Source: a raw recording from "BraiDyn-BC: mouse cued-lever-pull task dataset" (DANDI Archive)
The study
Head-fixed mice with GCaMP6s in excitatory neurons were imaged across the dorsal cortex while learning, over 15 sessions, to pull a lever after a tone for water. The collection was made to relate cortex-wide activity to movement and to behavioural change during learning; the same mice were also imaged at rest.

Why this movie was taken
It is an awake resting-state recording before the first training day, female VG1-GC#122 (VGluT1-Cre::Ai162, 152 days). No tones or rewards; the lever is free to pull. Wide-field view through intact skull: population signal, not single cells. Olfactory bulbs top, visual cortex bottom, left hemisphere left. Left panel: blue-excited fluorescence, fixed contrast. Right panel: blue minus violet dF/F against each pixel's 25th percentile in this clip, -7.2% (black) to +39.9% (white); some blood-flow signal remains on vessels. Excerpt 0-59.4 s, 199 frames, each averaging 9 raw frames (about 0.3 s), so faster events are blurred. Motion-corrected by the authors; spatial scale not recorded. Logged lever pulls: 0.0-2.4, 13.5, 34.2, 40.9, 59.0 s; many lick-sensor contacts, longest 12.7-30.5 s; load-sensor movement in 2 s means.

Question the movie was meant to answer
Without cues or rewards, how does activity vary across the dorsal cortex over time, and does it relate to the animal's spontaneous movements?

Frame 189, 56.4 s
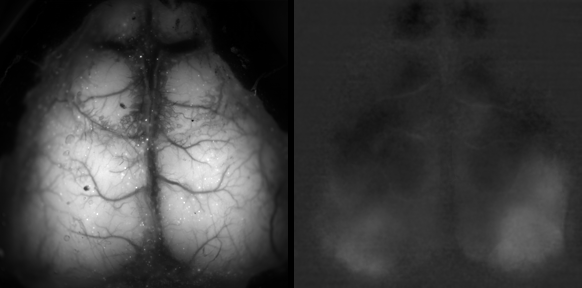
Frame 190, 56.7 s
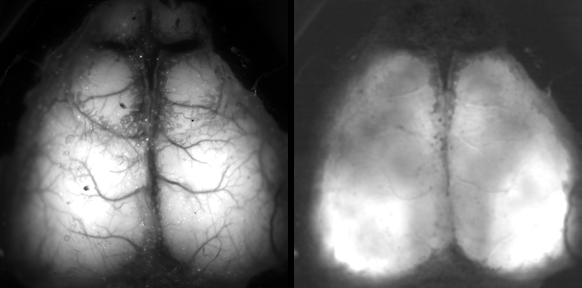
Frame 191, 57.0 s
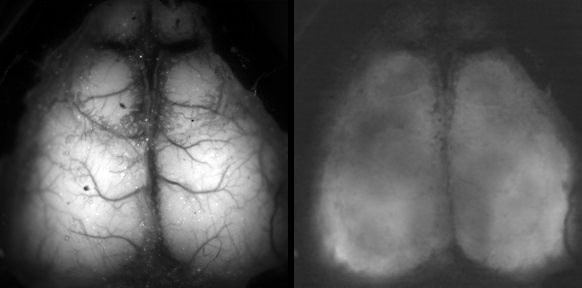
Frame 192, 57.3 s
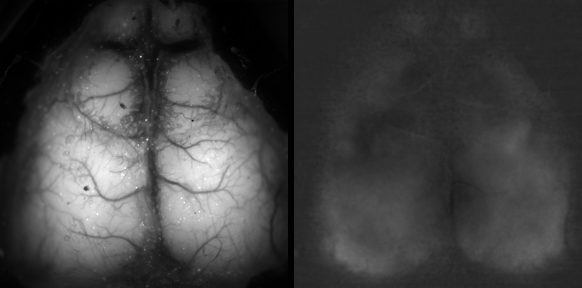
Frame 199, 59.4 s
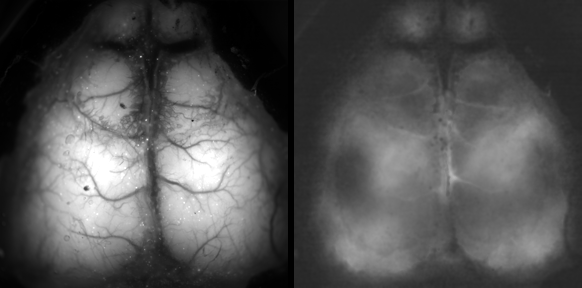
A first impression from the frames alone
A cortex-wide volley at 56.7 s rises in one frame and is mostly gone within 0.6 s, faster than GCaMP6s should clear. Seen: modest visual activity at 56.4 s becomes a surge that reaches the top of the scale at 56.7 s, about halves at 57.0 s and leaves only local traces at 57.3 s; blue-excited fluorescence brightens and dims with it. Measured body movement is low and no pull is logged. Established: GCaMP6s normally decays over a longer time. Inference: either the signal includes a fast non-calcium part (motion, blood volume, violet-channel change), or a very synchronous neuropil volley was cut short. Startle to an unlogged sound or vibration, a twitch, a drowsy-state up state or an abnormal discharge are all open; the posterior peak fits poorly with the anterolateral discharges known from some lines.

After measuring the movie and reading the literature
Brief cortex-wide calcium volley in a resting mouse
In a resting mouse in the dark, the whole imaged surface of the cortex brightened together for about half a second, most over visual cortex; the signal behaves like calcium activity fading at the indicator's ordinary speed, and similar flashes occurred again in this mouse and in another, with no known cause.

What could not be tested comes first: raw violet and blue at 30 Hz, full-rate load sensor, video and LFP were not available. The cause of this event is therefore open.

The first reader saw a cortex-wide flash at 56.7 s and asked whether its quick disappearance betrayed something other than calcium. The flash is there: the cortical mean rose from 1.9 to 27.7 % in one 0.3 s frame, then fell to 14.3, 4.0 and -1.5 %. Every masked cortical pixel rose more than 10 %, most over visual and lateral cortex of both hemispheres, while the olfactory bulb changed little. Activity in right visual cortex just before was of a size seen in a quarter of frames, so a posterior start is only suggested.

The surge behaves like calcium. Violet, reconstructed in unclipped pixels, stayed within 0.7 % during the surge and dipped 2.6 % about 0.9 s later. Such a dip follows 18 of 19 brief events, as a blood response would. Image shift was 0.1 px. Averaging can blur this event but not create it.

The speed argument is weak. The time constant was 0.44 s, half-time about 0.3 s; published GCaMP6s means are 0.36 to 0.65 s with wide spread. Against this, it is the largest absolute fall in six clips, and 15 of 18 other brief events keep a larger share at 0.3 s. Three decay faster, so it lies in a fast tail, not outside. A dip below the earlier level may explain the rest.

It is not alone. Brief wide events occur in 4 of 5 other movies (17 events), but fully cortex-wide ones in 2 of 5 (7 events), in this mouse and one other. Three of seven in this mouse's day 8 session resemble this posterior map (r 0.54-0.83); four do not.

Two contexts pull apart. Events follow low bulb signal (p = 0.001, post hoc, not significant in this clip alone), which hints at quiet; yet 14 of 26 coincide with lever-pull onsets against 6.4 by chance (p = 0.003), which hints at movement. In this clip none of three coincide, although licking contact began at 56.0 s.

A physiological burst is most likely, with twitch or startle next. An interictal-like discharge, known from other GCaMP6 lines (PMC5604087), remains possible, but posterior weighting, varying maps and pull locking speak against it. The passages read in the source do not mention such events. I score it as real and fairly ordinary.

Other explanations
1. Twitch, startle or small movement, about 25 %, may overlap with the first. Across six movies 14 of 26 brief events lie within 0.45 s of a pull onset, chance 6.4, p = 0.003, mostly from 131033 (7 of 9) and 766 (5 of 8); this clip 0 of 3, nearest pull 2.15 s away. This speaks against a pure quiet-state reading for the group, but not for movement here, except that licking contact began at 56.0 s. In 131033 only 6 of 12 short pulls had an event.
2. Interictal-like discharge, about 15 %. For: large and brief, set apart in the prominence-width plot; columns of such peaks in 766 and 131033. Against: about half of the grouped events coincide with pulls; maps vary from visual to frontal-lateral; posterior weighting, whereas published events were largest anterolaterally and usually small or rare in visual cortex. No LFP.
3. Light leak or unlogged sound or vibration, about 5 %: darkness and sound attenuation make it unlikely, not excluded.
4. Motion, lamp or blood-flow artefact: under 5 %.
5. Fast non-calcium part: not required, since other events decay as fast; not strictly excluded without raw violet.

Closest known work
PMC5604087 (opened in passages), nearest: brief, wide, bilateral interictal-like events over 10 % dF/F in some GCaMP6 lines, found by prominence versus width. Same: size, brevity, symmetry, extent. Different: anterolateral emphasis, LFP confirmation, other lines; the keyword Ai162 returned no passage naming it. Slc17a7-Cre;Camk2a-tTA;Ai93 had them in 1 of 5 mice. Left as new: only that brief, wide events with variable focus are seen in this line; whether they are the same kind is untested.
PMC4177405 (opened in passages): GCaMP6s half-decay, which explains the speed.
PMC6510533 (abstract only): bilateral ongoing fluctuations without stimuli or overt behaviour.
PMC10089924 (abstract only): bi-hemispheric synchrony when arousal-driven activity falls.
PMC5550430 (abstract only): drug-induced interictal events starting in V1 of awake mice.

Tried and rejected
Lamp jump (bulb); image motion (0.1 px); repeated frames; haemodynamic origin (violet flat, then dips); one stereotyped map (r -0.40 to 0.83 in the same mouse after alignment); my first claim that the volley demonstrably begins posteriorly (precursor level occurs in about a quarter of frames); my first count of 6 events in 766 (it is 7); my first uncorrected map correlation of 0.76 (0.83 after a 10 px shift, anatomy r 0.97); pull locking as a rule in every movie (0 of 3 here); decay clearly outside the dataset range (it is in the fast tail).
Processing: averaging 9 raw frames blurs the event, so it cannot create a faster decay, but hides true onset and width and can make a rise look one-frame. The corrected panel saturates and could distort the peak; blue and violet checks on unclipped pixels agree. The clip is one minute of ten, so rates are rough. Baseline percentile and display scale cannot make a one-frame surge.

